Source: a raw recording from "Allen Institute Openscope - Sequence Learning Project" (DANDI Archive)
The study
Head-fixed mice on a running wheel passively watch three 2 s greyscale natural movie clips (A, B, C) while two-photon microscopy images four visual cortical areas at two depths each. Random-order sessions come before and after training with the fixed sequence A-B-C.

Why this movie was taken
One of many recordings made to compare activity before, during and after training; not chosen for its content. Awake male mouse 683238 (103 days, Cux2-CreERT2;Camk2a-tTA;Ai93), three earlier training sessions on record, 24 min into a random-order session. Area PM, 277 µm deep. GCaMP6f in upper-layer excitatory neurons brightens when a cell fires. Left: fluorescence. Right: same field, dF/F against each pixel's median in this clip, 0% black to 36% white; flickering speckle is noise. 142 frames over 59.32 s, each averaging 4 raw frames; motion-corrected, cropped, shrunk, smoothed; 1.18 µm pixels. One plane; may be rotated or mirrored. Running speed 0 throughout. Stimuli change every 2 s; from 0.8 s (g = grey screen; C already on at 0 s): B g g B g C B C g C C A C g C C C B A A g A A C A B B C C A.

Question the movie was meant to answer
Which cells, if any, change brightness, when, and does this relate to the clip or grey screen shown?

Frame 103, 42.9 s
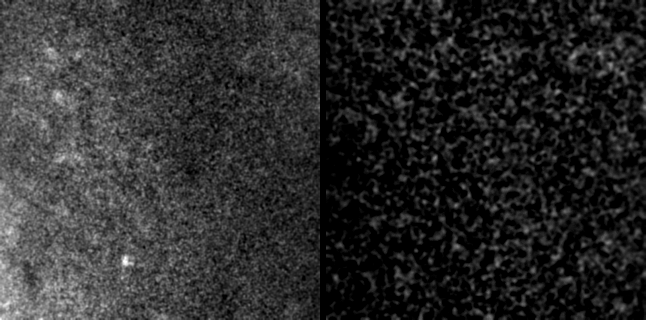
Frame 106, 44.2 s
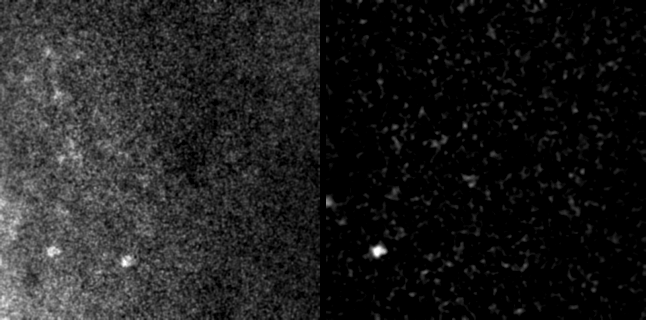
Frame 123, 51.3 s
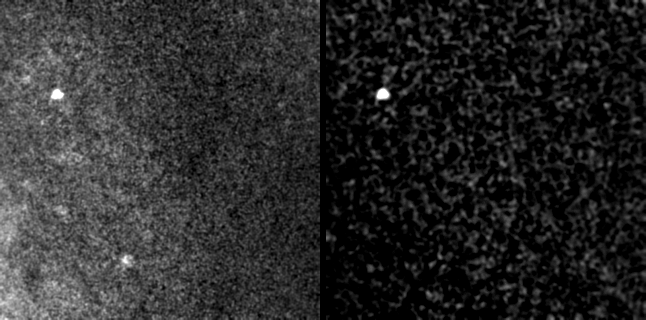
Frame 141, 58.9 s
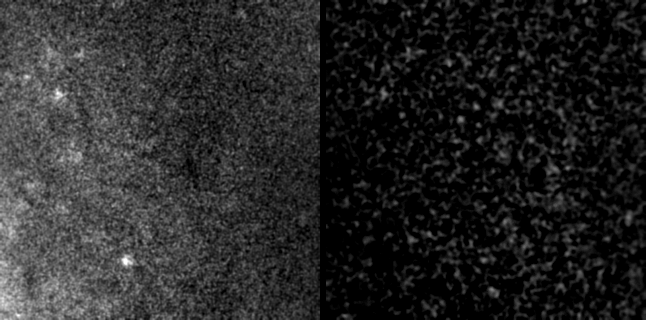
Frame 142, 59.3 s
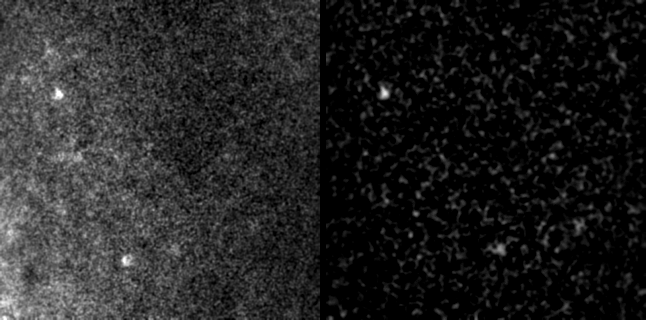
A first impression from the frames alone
The B-linked neurons first fall silent together on the only B that follows A, the order used in training. Seen: the late-B soma fired in the first four Bs (once weakly) and the corner soma clearly in the first three. Both are silent in the last two Bs. From the stimulus list, the first four Bs followed C, grey, C and C. The B at 50.8 s is the only one in the movie that follows A, and the next B is a repeat. Known: responses to expected or repeated stimuli can be reduced in sensory cortex. Inference: the loss, put down to adaptation, state or gaze in the notes, could be suppression of a predicted B followed by repetition suppression. One trial, fully confounded with time in the clip, cannot decide; the corner soma had already weakened in the fourth B, which favours a slow decline.

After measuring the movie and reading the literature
Quiet neurons: order of clips not to blame
A few mouse visual-cortex cells stop answering movie clip B late in a one-minute recording; the one cell that could be tested had answered B after A two days earlier, so unreliable or fading responses explain the silence better than learned prediction, though the cause is untested.

In the posteromedial visual area of an awake, stationary mouse, a few upper-layer neurons brightened to movie clip B and stopped late in a one-minute recording. The first fully silent B is the only one of six that follows A, the trained order. Was B suppressed because it was predicted?

First, the limits. The question needs many Bs sorted by predecessor, in these cells, before and after training, with pupil data. These excerpts cannot supply that. One trial in three cells is all there is, and the cells were picked for the pattern.

The silence is seen in 3 of 3 cells. Movement, blur and bleaching do not explain it, and averaging four frames could not erase transients of this size. But only 1 of 3, the edge soma, first falls silent there. The corner soma and neighbour had already faded at the fourth B, which followed C. Two failures landing on the last two of six Bs has a chance of 0.067 per cell.

One direct test was possible, in one cell. Two days earlier the same field was filmed during training, when every B followed A. The corner soma is recognisable (match 0.96) and fired clearly to 5 of 9 A-preceded Bs, at 31-55%, with weak responses (2.5, 14, 17%) in the last three. So A before B did not silence that cell then. Its decline with a constant predecessor is borderline (p 0.05-0.07). Five days after the main movie, the soma at that position, less surely the same cell, fired to 1 of 7 Bs, none of them after A. The edge soma and neighbour could not be tested.

Is it slow fading? Partly. Active ROIs thin out over the clip in all three recordings of this mouse against one null, but in 2 of 3 against a stricter one, and in 0 of 3 other animals. In training, 0 of 10 B-active ROIs decline significantly on their own. An excerpt that opens during an active spell would look the same. Other animals show no consistent effect of a preceding A, from 3-5 cells each; some values are low after A.

I therefore hold that the silence reflects unreliable movie responses, possibly with fading in this field (85% for the family; fading itself 55%). Whether adaptation, arousal, gaze or chance is the cause is untested. Prediction that emerged only after later training keeps about 5%.

The record links no paper and I found none. The nearest work opened, PMC10849505, reports slow within-session drift and no significant substitution error after sequence training in V1. Stochastic movie responses (PMC8397750) and state dependence (PMC9481246) are also in print. Nothing is left as new beyond one PM example.

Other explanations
1. Learned suppression of a predicted B after A, about 5%. For: the only A-to-B trial is silent in 3 of 3 named cells, and the edge soma answered 4 of 4 Bs not after A or B. Against: corner soma fires on 5 of 9 A-preceded Bs in training; 2 of 3 cells had faded at a C-preceded B; the corner position is silent to 6 Bs without A later. Not excluded: suppression that built up after the training clip. The edge soma and neighbour could not be tested there, being nearly inactive or not B-locked.
2. Repetition suppression of the second B (52.8 s), about 3% as the cause. The cells were already silent on the first of the pair. In rec_16014912 the matched corner soma went from 58% to 2% on an immediate repeat, which fits it there, but it stayed silent afterwards.
3. Cross-adaptation from several A clips (5 of 7 clips from 36.8 to 50.8 s), about 6%. Against: one A precedes every B in training and the cell responds; loss occurs with one A in rec_16014912 before most of the silent Bs.
4. Drift, focus or bleaching: under 2%.

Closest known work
Nearest: PMC10849505 (opened, passages). V1 L2/3 two-photon imaging with ABCD grating training; no significant prediction error to unexpected substitution, and slow drift of representations within a session, possibly bleaching, repetition suppression, adaptation or arousal. Same: trained order, L2/3, within-session change. Differs: V1, 250 ms gratings, large counts. Left as new here: nothing beyond one PM example with 2 s movie clips.
PMC8397750 (opened, passages): V1 natural-movie responses are sparse episodes with largely stochastic trial-to-trial variation; V1 and weeks.
PMC9481246 (opened, passages): similarity of responses to repeated natural movies depends on pupil/behavioural state; Neuropixels, blocks more than an hour apart.
PMC8397766 (opened, passages): drift of V1 movie responses across sessions, not within a minute.
PMC12803279 (opened, passages): global context and stimulus-specific adaptation in V1, the effect the first reader had in mind; oddball gratings.

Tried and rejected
- My first wording, field-wide waning, was too strong: 3 of 3 clips of this mouse by independent shifts, 2 of 3 by joint shifts, 0 of 3 other animals, 0 of 10 single B-active ROIs significant in training. Narrowed.
- A loose ROI threshold picked up edge and dim noise (43 'B cells' of 107). Replaced. The a check set excluded border cells, the corner soma among them; a check includes them.
- Predecessor comparison in three other animals (3-5 B-cells each). V1: after A 3/5 and 0/5, after C 1/5, 2/5, 1/5. AM: after A 1/3 and 0/3. LM: after A 2/5 and 1/5; after C 2/5, 1/5, 4/5. Two of the three animals include low values after A (V1 0/5, AM 0/3), which would fit suppression, but also the V1 maximum (3/5, tied with B repeats). Too few to decide.
- Edge soma and neighbour in the training clip: nearly inactive or not B-locked, so no test.

